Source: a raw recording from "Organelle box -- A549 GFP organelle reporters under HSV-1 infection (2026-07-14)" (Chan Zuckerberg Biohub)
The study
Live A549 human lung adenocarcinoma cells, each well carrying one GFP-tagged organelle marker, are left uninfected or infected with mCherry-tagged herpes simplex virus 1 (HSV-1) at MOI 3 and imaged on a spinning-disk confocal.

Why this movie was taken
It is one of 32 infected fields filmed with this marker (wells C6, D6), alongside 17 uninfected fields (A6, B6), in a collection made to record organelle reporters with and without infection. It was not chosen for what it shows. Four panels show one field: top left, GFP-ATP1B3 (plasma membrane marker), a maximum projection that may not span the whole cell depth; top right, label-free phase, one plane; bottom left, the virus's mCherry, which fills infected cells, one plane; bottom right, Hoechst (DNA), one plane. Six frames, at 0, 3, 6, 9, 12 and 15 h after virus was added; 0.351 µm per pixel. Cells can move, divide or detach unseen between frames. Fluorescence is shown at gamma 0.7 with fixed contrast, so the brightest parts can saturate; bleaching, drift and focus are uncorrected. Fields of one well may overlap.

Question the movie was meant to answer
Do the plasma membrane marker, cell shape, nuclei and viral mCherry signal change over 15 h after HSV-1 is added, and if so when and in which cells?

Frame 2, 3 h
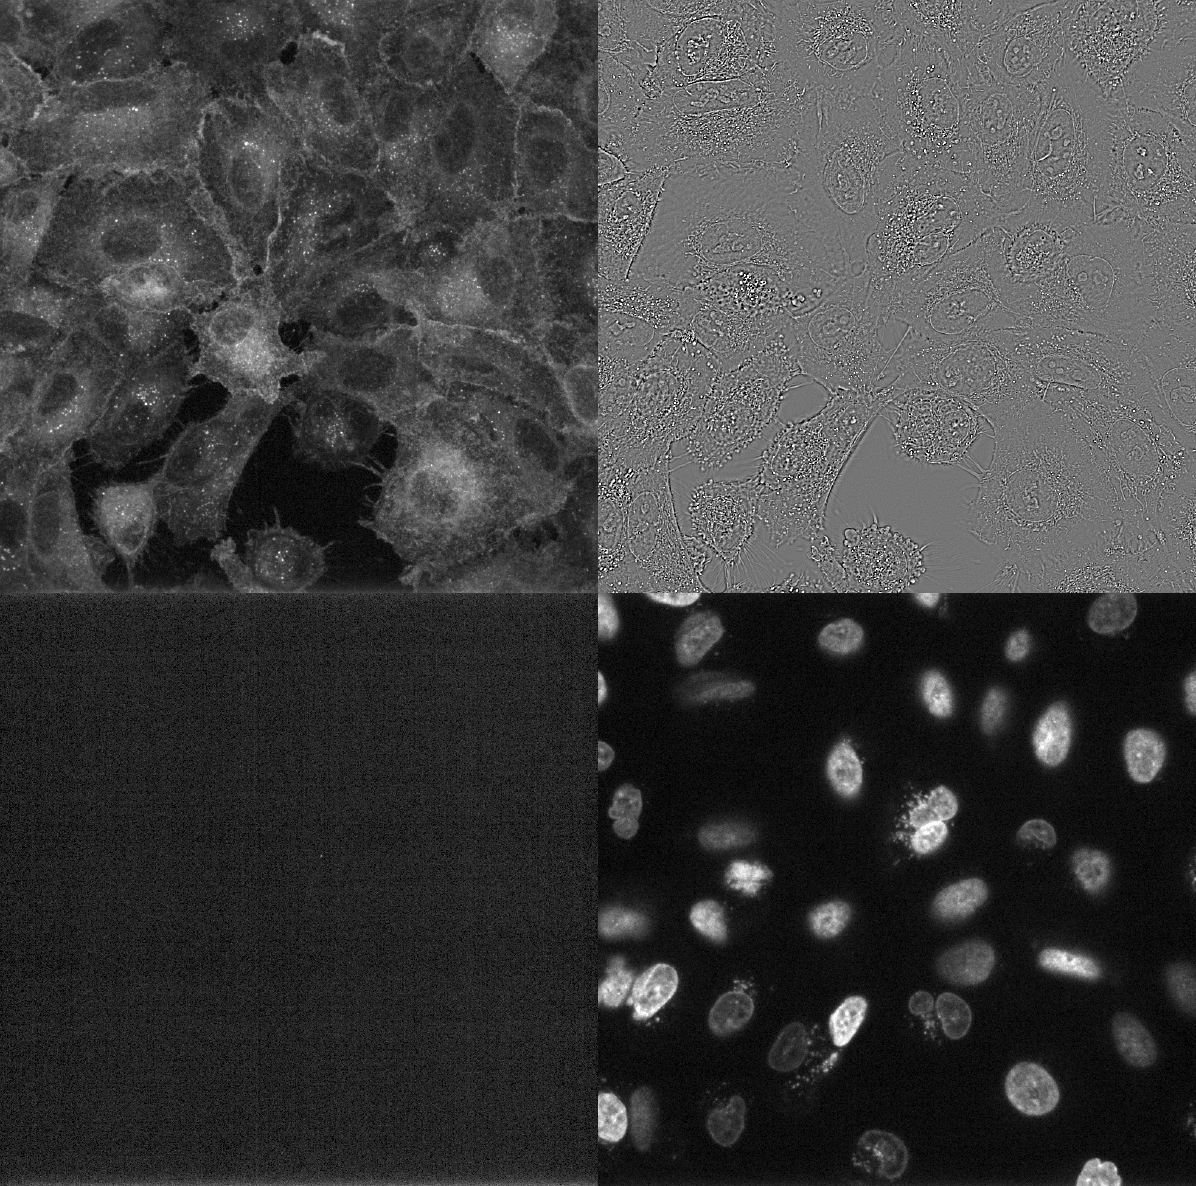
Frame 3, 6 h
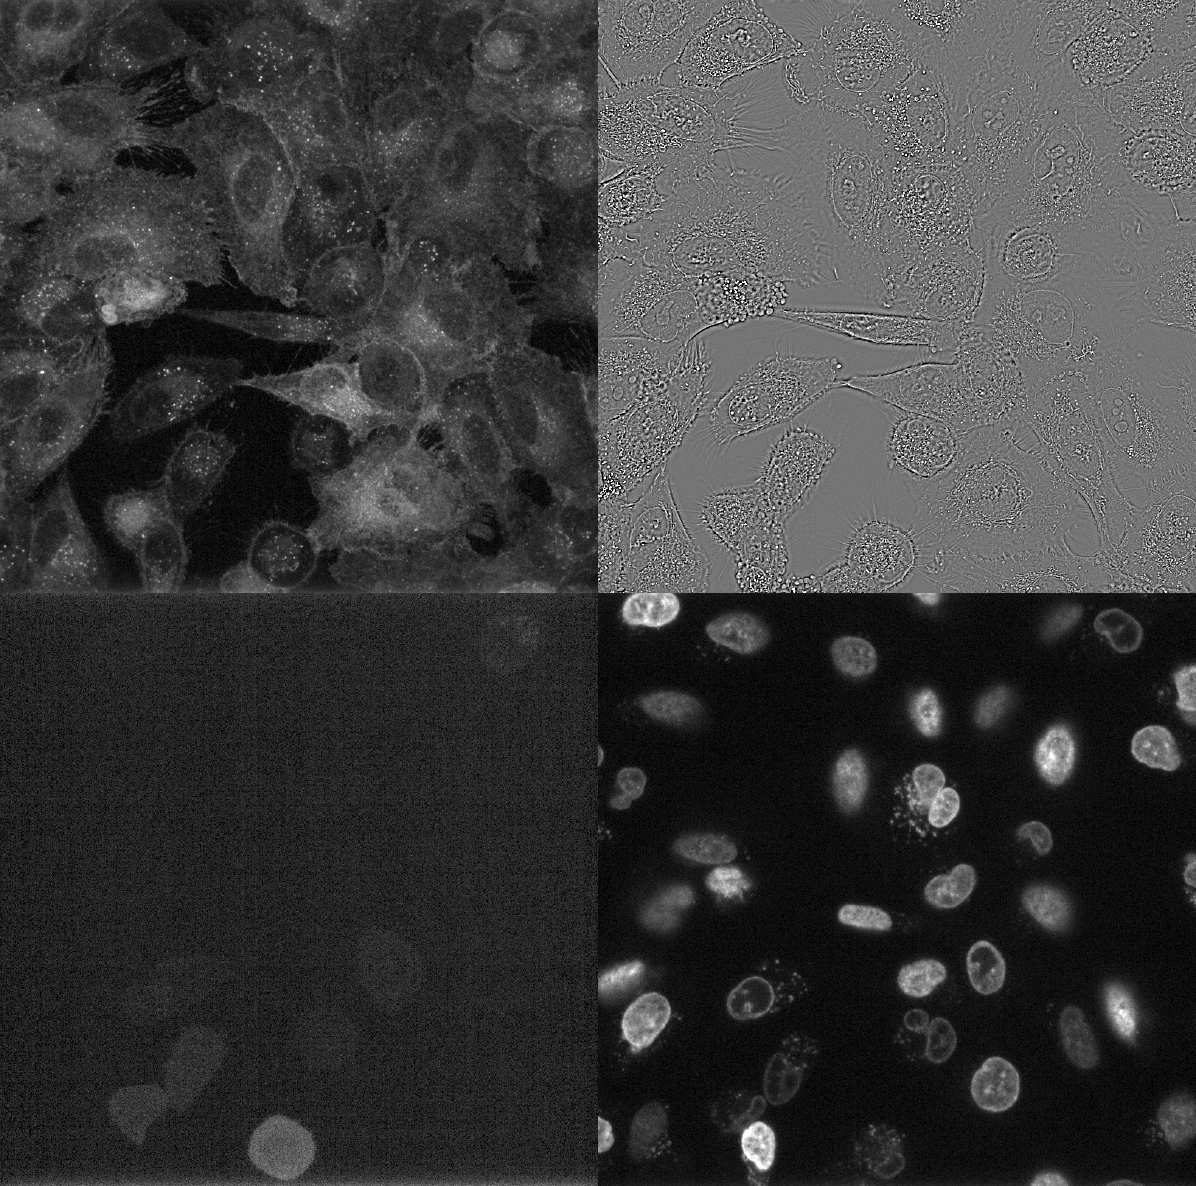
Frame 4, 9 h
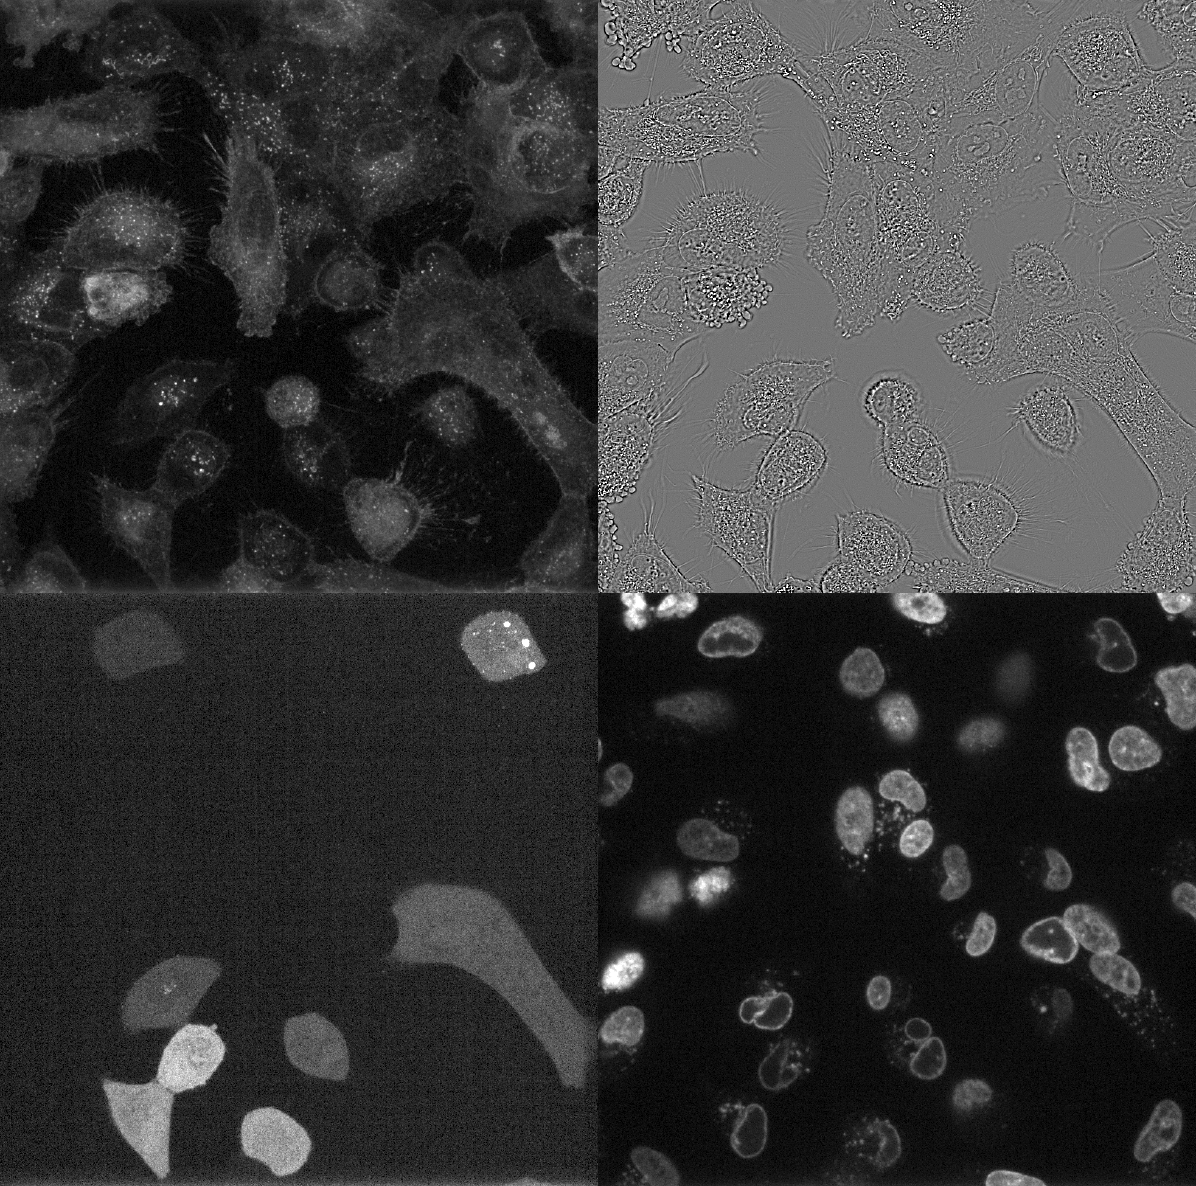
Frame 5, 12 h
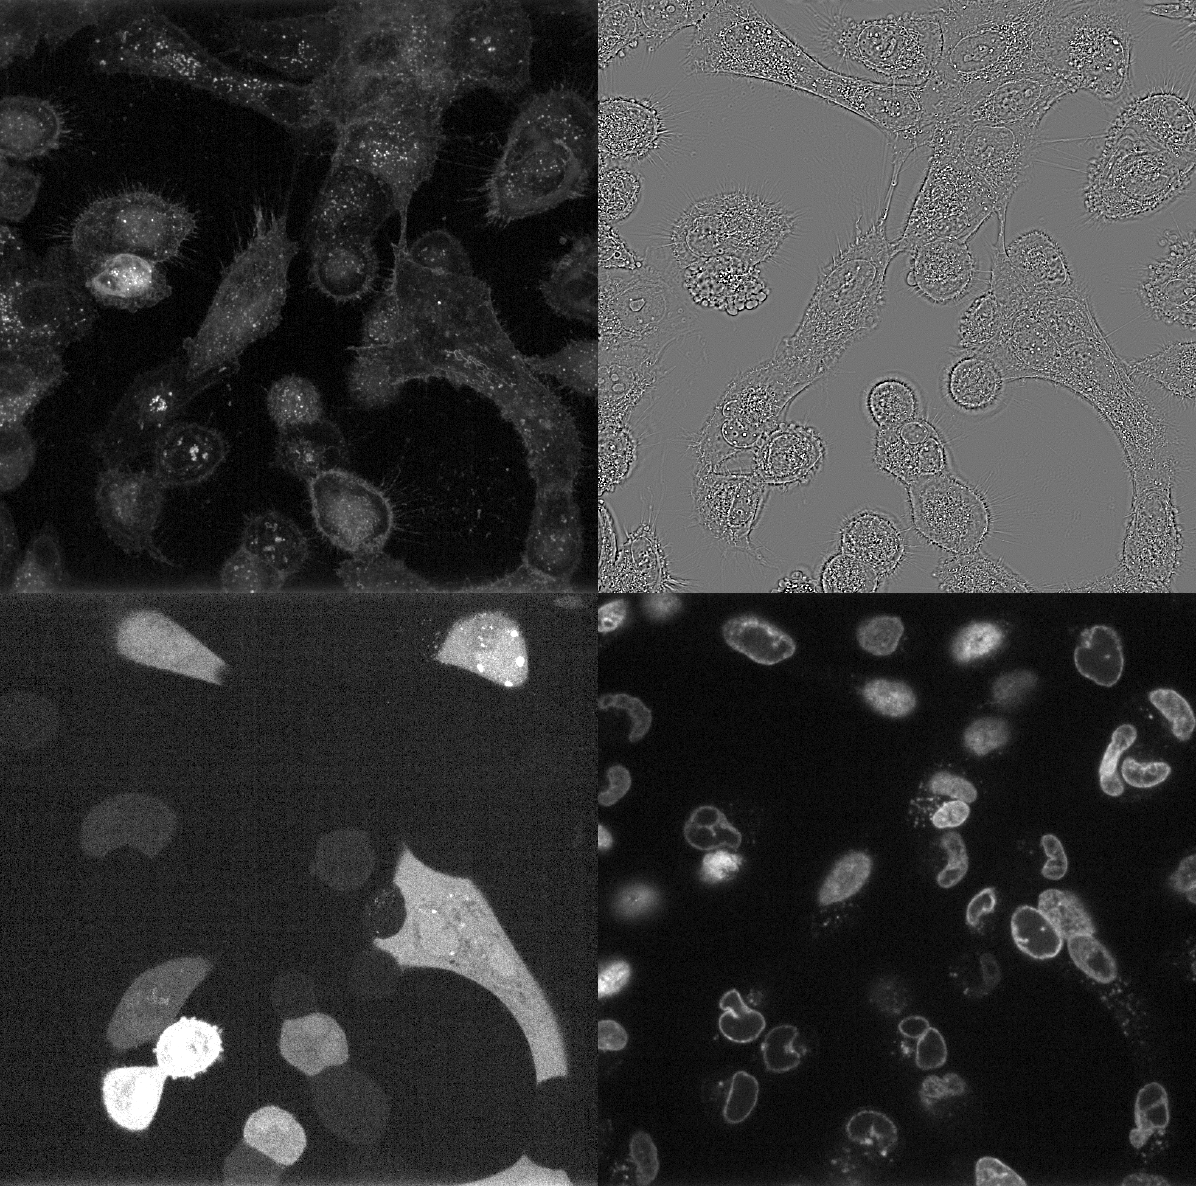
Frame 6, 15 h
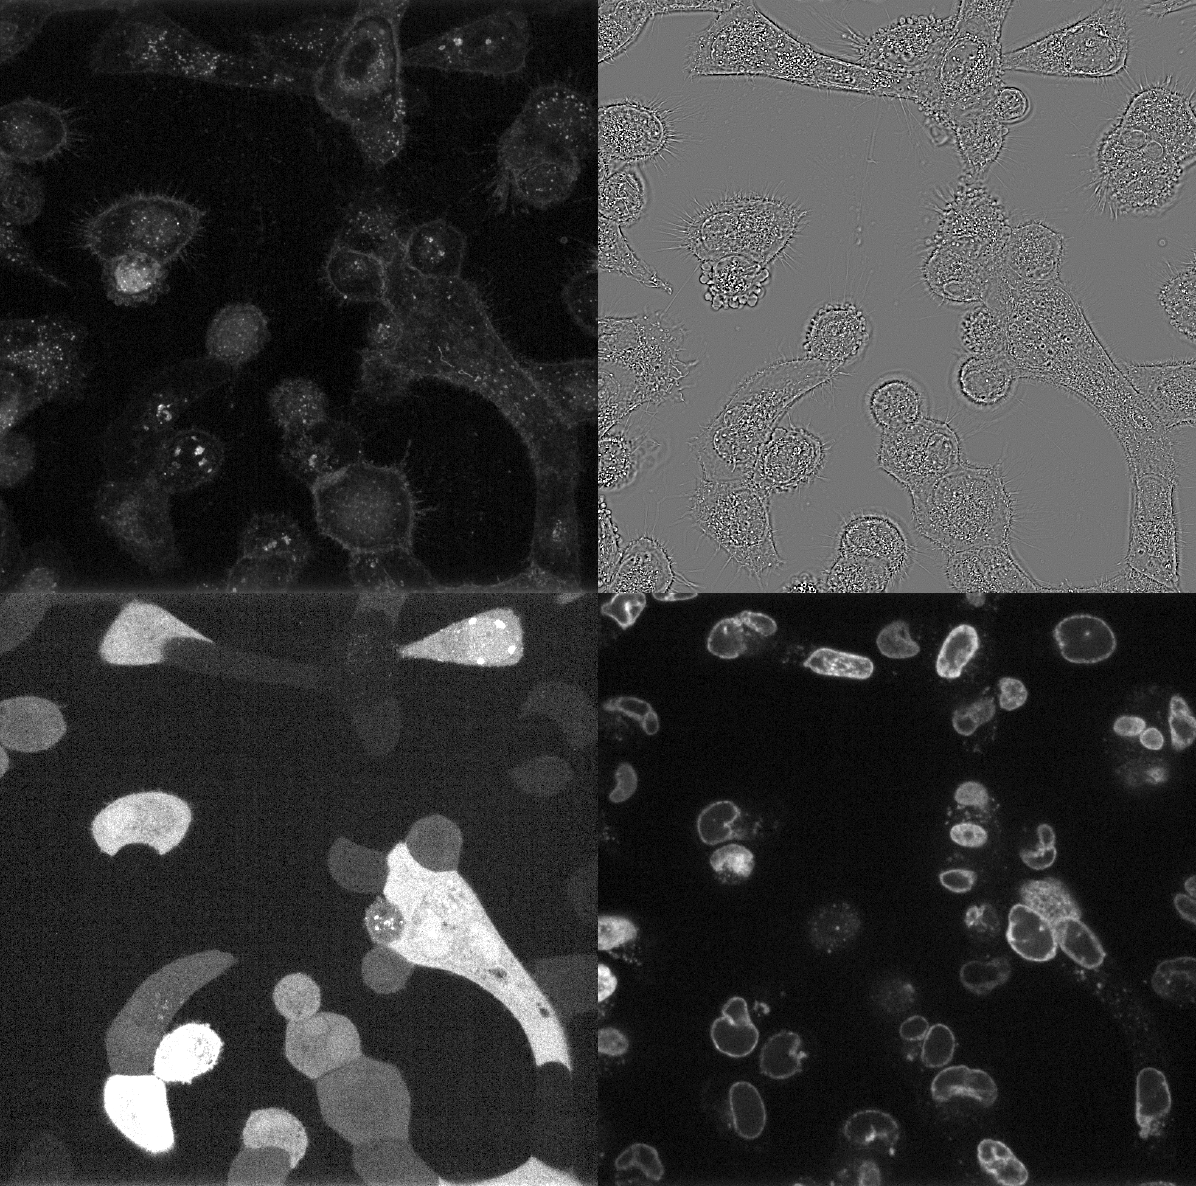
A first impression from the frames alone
One infected cell probably fuses with less advanced neighbours, then stays spread while single expressors round up. Frames: by 9 h mCherry evenly fills a long body with three nuclei, only one of them clearly hollow; the likely source at 6 h was a small faint outline around one hollow nucleus. The body remains broad and elongated to 15 h and brightens strongly, while many mononucleate expressors are compact. Sharp mCherry steps remain at its borders. Established: HSV-1 glycoproteins can fuse cells, though many strains do so rarely. Inference: a single early local fusion, with the later partners' nuclei lagging. Pre-existing multinucleation or overlap is not excluded, because the merger fell between frames.

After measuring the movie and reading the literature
An infected cell probably merges with two neighbours
Between 6 and 9 hours after herpes virus was added, one lung cell already making viral marker probably fused with two neighbours that showed none yet, giving one cell with three nuclei; similar before-and-after pairs were seen for 3 of about 17 early-marked cells in four fields.

What could not be tested comes first. Nobody filmed the membrane merger, there is no 3D membrane stack here, and no fusion block was done, so cause is inferred. A GFP membrane test was run and failed: profiles between the three nuclei (peak/median 1.27-1.98) overlap those across real borders (1.26-2.36). Uninfected cells lack a cytoplasmic fill, so the decisive test cannot be applied to them.

What is seen is still strong. At 6 h one small cell carries faint mCherry and one hollow nucleus, with unlabelled mononucleate neighbours. At 9 h three abutting nuclei lie in one elongated body of about 2,100 µm² whose mCherry declines smoothly from 0.237 to 0.202, unsaturated. Steps in mCherry separate inside from border cleanly: 0.10-0.18 in 8 of 8 internal paths, 0.35-0.73 in 8 of 8 border paths. No three-nucleus cluster was nearby at 0-6 h, which speaks against the first reader's own main alternative. I put fusion at about 87%; which neighbours joined is a tracking inference over 3 h.

It recurs, but in a minority: of about 17 early mCherry-positive cells in four infected fields, 3 join added nuclei by 9 h (one each in main, D6_4, C6_2) and about 14 do not, including brighter ones. C6_6 gave none of 3. Two uninfected movies showed no obvious merger in 7 frames each, though binucleate cells were present. Two of the three events come from one well.

The other parts are weaker. The body does remain elongated, but its area per nucleus at 15 h, about 585 µm², barely exceeds single expressors, and its brightness is ordinary. One acquired nucleus hollows by 12 h and another stays stippled to 15 h, but binucleates that predate mCherry are also unequal, and the measure changes with focus, so lag neither proves fusion nor establishes independence of nuclei.

Could the processing produce it? The mCherry and Hoechst panels are single planes, so projection did not create the shared pool; a single plane could miss thin overlap or an out-of-plane wall. GFP is a maximum projection and may blur membranes. The 3 h sampling hides the merger and makes identities uncertain. Reduction in size could soften a border, but borders in the same frames stay sharp.

There is no source paper. The nearest opened paper, PMC5962101, treats HSV-1 fusion as rare and drug-induced; PMC10675736 shows limited fusion by a natural strain. Fusion with adjacent uninfected cells is a standard model (PMC13556964). In nine searches of open papers I found no comparable live before/after pairs in A549. This is a new case of a known kind, in three events, with the virus strain unknown.

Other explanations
Probabilities are judgements.
Overlapping or closely apposed separate cells: about 6%. For: GFP does not exclude it, mCherry is one plane. Against: needs equal mCherry in three cells, while all 8 border paths tested show steps.
Cell already multinucleate at 0-3 h (the stated refutation): about 3%. For: binucleates pre-exist in infected and uninfected wells. Against: no three-nucleus cluster nearby at 0-6 h.
Division failure: about 1%. Mitoses occur in controls, but none is seen here at 6 h.
mCherry passage through bridges without full fusion: about 2%; not excluded by colour alone, but does not explain three abutting nuclei in one outline.
Spontaneous, virus-independent fusion: about 1%. It would still be fusion; the low figure rests on only two control fields with a weaker test.
Display artefact: excluded as the cause of the shared pool (unsaturated at 9 h).

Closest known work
PMC5962101 (opened at passages), nearest: HSV-1 cell fusion, stated to be rare in HSV-1 infections, induced with salubrinal and scored at 12-18 h in fixed or dissociated cells, mainly Vero, including MOI 3. Same: HSV-1-associated multinucleate cells. Differs: drug-induced, endpoint, no before/after live pairs.
PMC10675736 (opened at passages): natural strains differ, HB94 strongly syncytial, HN19 only a small portion of membrane fusion; Vero, 24 h, MOI 0.01, fixed. Small fusion without drug is therefore known.
PMC13556964 (opened at passages): review; infected cells fusing with adjacent uninfected tumour cells is the standard model for syncytial HSV-1.
PMC5671993 (abstract in a check, opened at passages): onset of HSV-1 expression differs by more than 3 h between cells; no cell-cell fusion in passages read.
PMC6249643 (opened at passages): live HSV-1 cytopathic effects in HeLa; no HSV-1 cell fusion in passages read.
PMC10892784 (not opened, abstract): hyperfusogenic gB enhances cell-cell fusion.
Left as new: only live before/after pairs of small 6-9 h mergers in this A549 dataset, in 3 events.

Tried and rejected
GFP line profiles as a test of membrane between nuclei: failed its positive control, so dropped as evidence. Nuclear lag as proof of fusion: rejected. 'Stays spread' as special: weakened by area per nucleus. Automatic 6 h mCherry detection missed the known sources in main and D6_4, so the tally of 3 of about 17 is by eye and is not a rate. Automatic nuclear segmentation merged the three nuclei at 15 h, so manual centres were used. Core/rim in defocused 0-6 h nuclei is unreliable. 6 h mCherry steps are near noise and not used to prove borders (0.18-0.23 even between two unlabelled cells).

